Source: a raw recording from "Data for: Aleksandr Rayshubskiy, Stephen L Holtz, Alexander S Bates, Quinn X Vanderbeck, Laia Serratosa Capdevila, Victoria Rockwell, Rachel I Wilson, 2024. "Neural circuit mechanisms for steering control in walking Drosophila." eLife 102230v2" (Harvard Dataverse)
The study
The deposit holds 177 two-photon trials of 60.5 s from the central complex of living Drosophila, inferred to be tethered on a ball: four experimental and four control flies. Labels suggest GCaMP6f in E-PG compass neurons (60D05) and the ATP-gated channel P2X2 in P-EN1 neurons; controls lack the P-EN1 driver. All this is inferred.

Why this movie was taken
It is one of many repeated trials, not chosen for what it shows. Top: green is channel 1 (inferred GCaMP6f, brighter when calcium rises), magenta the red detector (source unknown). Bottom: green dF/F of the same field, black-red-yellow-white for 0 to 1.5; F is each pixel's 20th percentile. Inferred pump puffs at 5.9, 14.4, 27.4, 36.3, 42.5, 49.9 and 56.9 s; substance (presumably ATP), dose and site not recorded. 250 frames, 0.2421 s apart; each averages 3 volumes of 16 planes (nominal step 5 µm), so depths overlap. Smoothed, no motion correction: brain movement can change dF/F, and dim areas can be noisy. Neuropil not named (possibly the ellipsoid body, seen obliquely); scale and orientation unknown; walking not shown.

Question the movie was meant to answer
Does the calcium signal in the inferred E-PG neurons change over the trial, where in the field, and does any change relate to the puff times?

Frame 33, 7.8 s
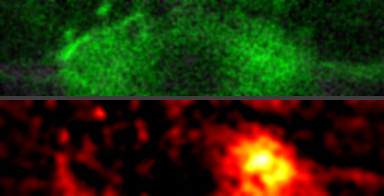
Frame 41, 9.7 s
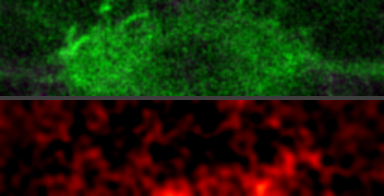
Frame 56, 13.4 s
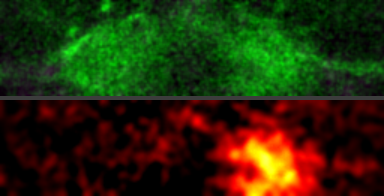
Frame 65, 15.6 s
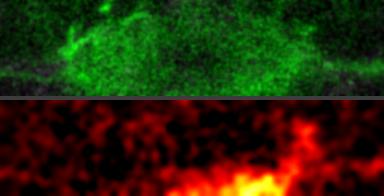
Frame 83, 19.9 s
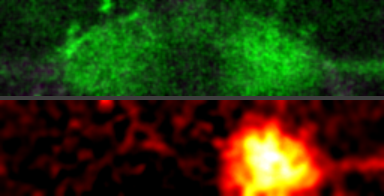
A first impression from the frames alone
E-PG signal is weak or already falling before all seven puffs, and the same border wedges fire after each one. Seen: a strong focus follows all seven puffs within about 0.7 s at nearly the same place (for example 27.9, 43.0, 50.5 and 57.6 s). The notes credit this to the puff. Every puff also arrives in a trough or decline: weak near 5.1-6.1 s, weakening at 14.1 s, faded by 26.7-27.5 s, falling by 36.2 s, falling by 42.3-42.5 s, faint at 50.1 s, quiet at 56.9 s. Inference: (a) the inferred puff times lag the real event, so bump collapse is the first part of the response and re-ignition the second; (b) puffs were given by hand or by rule when the fly or the bump was quiet; or (c) a bump that is not firmly held is easier for P-EN1 drive to re-seed. Quiet spells are common, so chance is also possible. Option (b) would inflate any puff-locked rise.

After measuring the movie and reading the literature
Puffs shift the fly compass; lulls ordinary
In this fly's brain compass, all seven chemical puffs were followed by activity shifting to much the same place, but the lull seen before the puffs was not reliably deeper than at random moments and was not seen in the three other experimental flies checked.

The fly's compass is a ring of E-PG neurons carrying a bump of activity. ATP puffed on P-EN1 neurons carrying P2X2 is meant to push that bump round. The reader saw, in fly 22, a bump in the same wedges after all seven puffs and a weak or falling bump before all seven.

The second part fails as stated. Only three of seven puffs come in clear lows; three come above the median. The bump before puffs averages 0.46 against 0.51 at random times (P=0.31), and no test of the trough is significant (P=0.12 at best). Falling is no commoner than usual (4 of 7 by peak, 2 of 7 by total). The lean is in the reader's direction, and seven puffs cannot exclude a modest dip.

The first part holds. With each puff predicted from the others, the change in activity matches on 7 of 7 (mean correlation 0.90), never equalled at shifted times. The rise reaches half-height 0.15-0.30 s after the pulse. The same test gives a match on 13 of 13 puffs in one movie from each of three other experimental flies, and on 2 of 7, no better than chance, in one control movie. Landing is not pinpoint: brightest-column spread is hardly below random in flies 19 and 23. The paper already reports jumps to the same place and few in controls.

The trough does not repeat. In the three other flies, 12 of 13 puffs follow above-median activity. Whether that is a true excess is uncertain: combined z is 4.3 when post-puff periods are excluded but frames are treated as independent, and 2.1 with circular shifts (1.3 with fly 22). In those flies the bump starts from a similar place before each puff, but not in fly 22. This fits the Methods, which say puffs were manually timed to maximise the jump. So the reader was right that puffs were not random, but quietness as the rule is unsupported. Why each puff was given is inference. The paper discards trials with a faded or already-moving bump, which limits this bias in its own analysis.

Imaging could have produced some of the quiet. In 86% of active frames in fly 22 the brightest point sits in the last ten rows above the cut lower border, so a bump can slip out of view. Depth averaging and 0.24 s frames can also blur a fast hand-over. Saturation and motion are small in this movie.

A lagging puff log is unlikely from the latencies, but the valve trace was not available and dye was unreadable. Easier re-seeding of weak bumps is not supported (rho +0.29, 20 puffs). Cause and mechanism were not tested here. The finding is ordinary and largely in the source paper.

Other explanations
(a) Logged puff lags the real event, so collapse is part of the response: about 5%. For: the departing lobe already falls before time 0 in fly23 and in fly22 at 36.3 and 42.5 s. Against: landing rises 0.15-0.30 s after the pulse on 7 of 7 in fly22; triggers were on one NI-DAQ board. The direct test, the valve trace, cannot be run; the red channel could not date dye.
(b) Puffs given when the bump was quiet: about 7%. Hand timing is documented, but for jump size; 12 of 13 puffs in the other flies follow above-median signal. Cannot be excluded in fly22, where the lean is towards quiet. Walking and experimenter notes are needed and absent.
(c) A weak bump is easier to re-seed: about 3%. Predicts a negative pre/post relation; rho=+0.64, p=0.12 (7 puffs) and +0.29, p=0.21 (20 puffs).
(d) Chance: part of the best explanation.
(e) Off-field bump: likely contributor given the 86% edge figure, but needs the uncropped ring, so untested.

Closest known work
PMC12279373 (opened), nearest: same dataset, same-place jumps, manual timing, control and exclusion of faded or moving bumps. Left over here: only the pre-puff amplitude comparison, which is null in fly22. Green et al. 2019 is cited there for the procedure and earlier bump jumps; PMC7688015, tried from memory for it, was not in the open collection, nor PMC6320684, tried for Green 2017: unchecked. PMC10881397 (opened, passages): ATP/P2X2 in the bridge, but in PFL2 cells with behaviour. PMC10881393 (opened, passages): no P2X2 stimulation found by the search terms. PMC5440168 (not opened; abstract): turn-excited neurons that update the compass.

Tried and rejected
Circular-shift and random-time nulls for a trough: not significant in fly22. Slope test: no excess of falling. Negative pre/post relation: not found. Red channel as puff clock: probable green bleed-through. Brain motion as the cause in fly22: shifts too small. My earlier statement that other flies are strongly brighter before puffs is weakened, since z drops from 4.3 to 2.1 with circular shifts. Not testable here: all 177 trials, valve trace, walking, the rest of the ring.

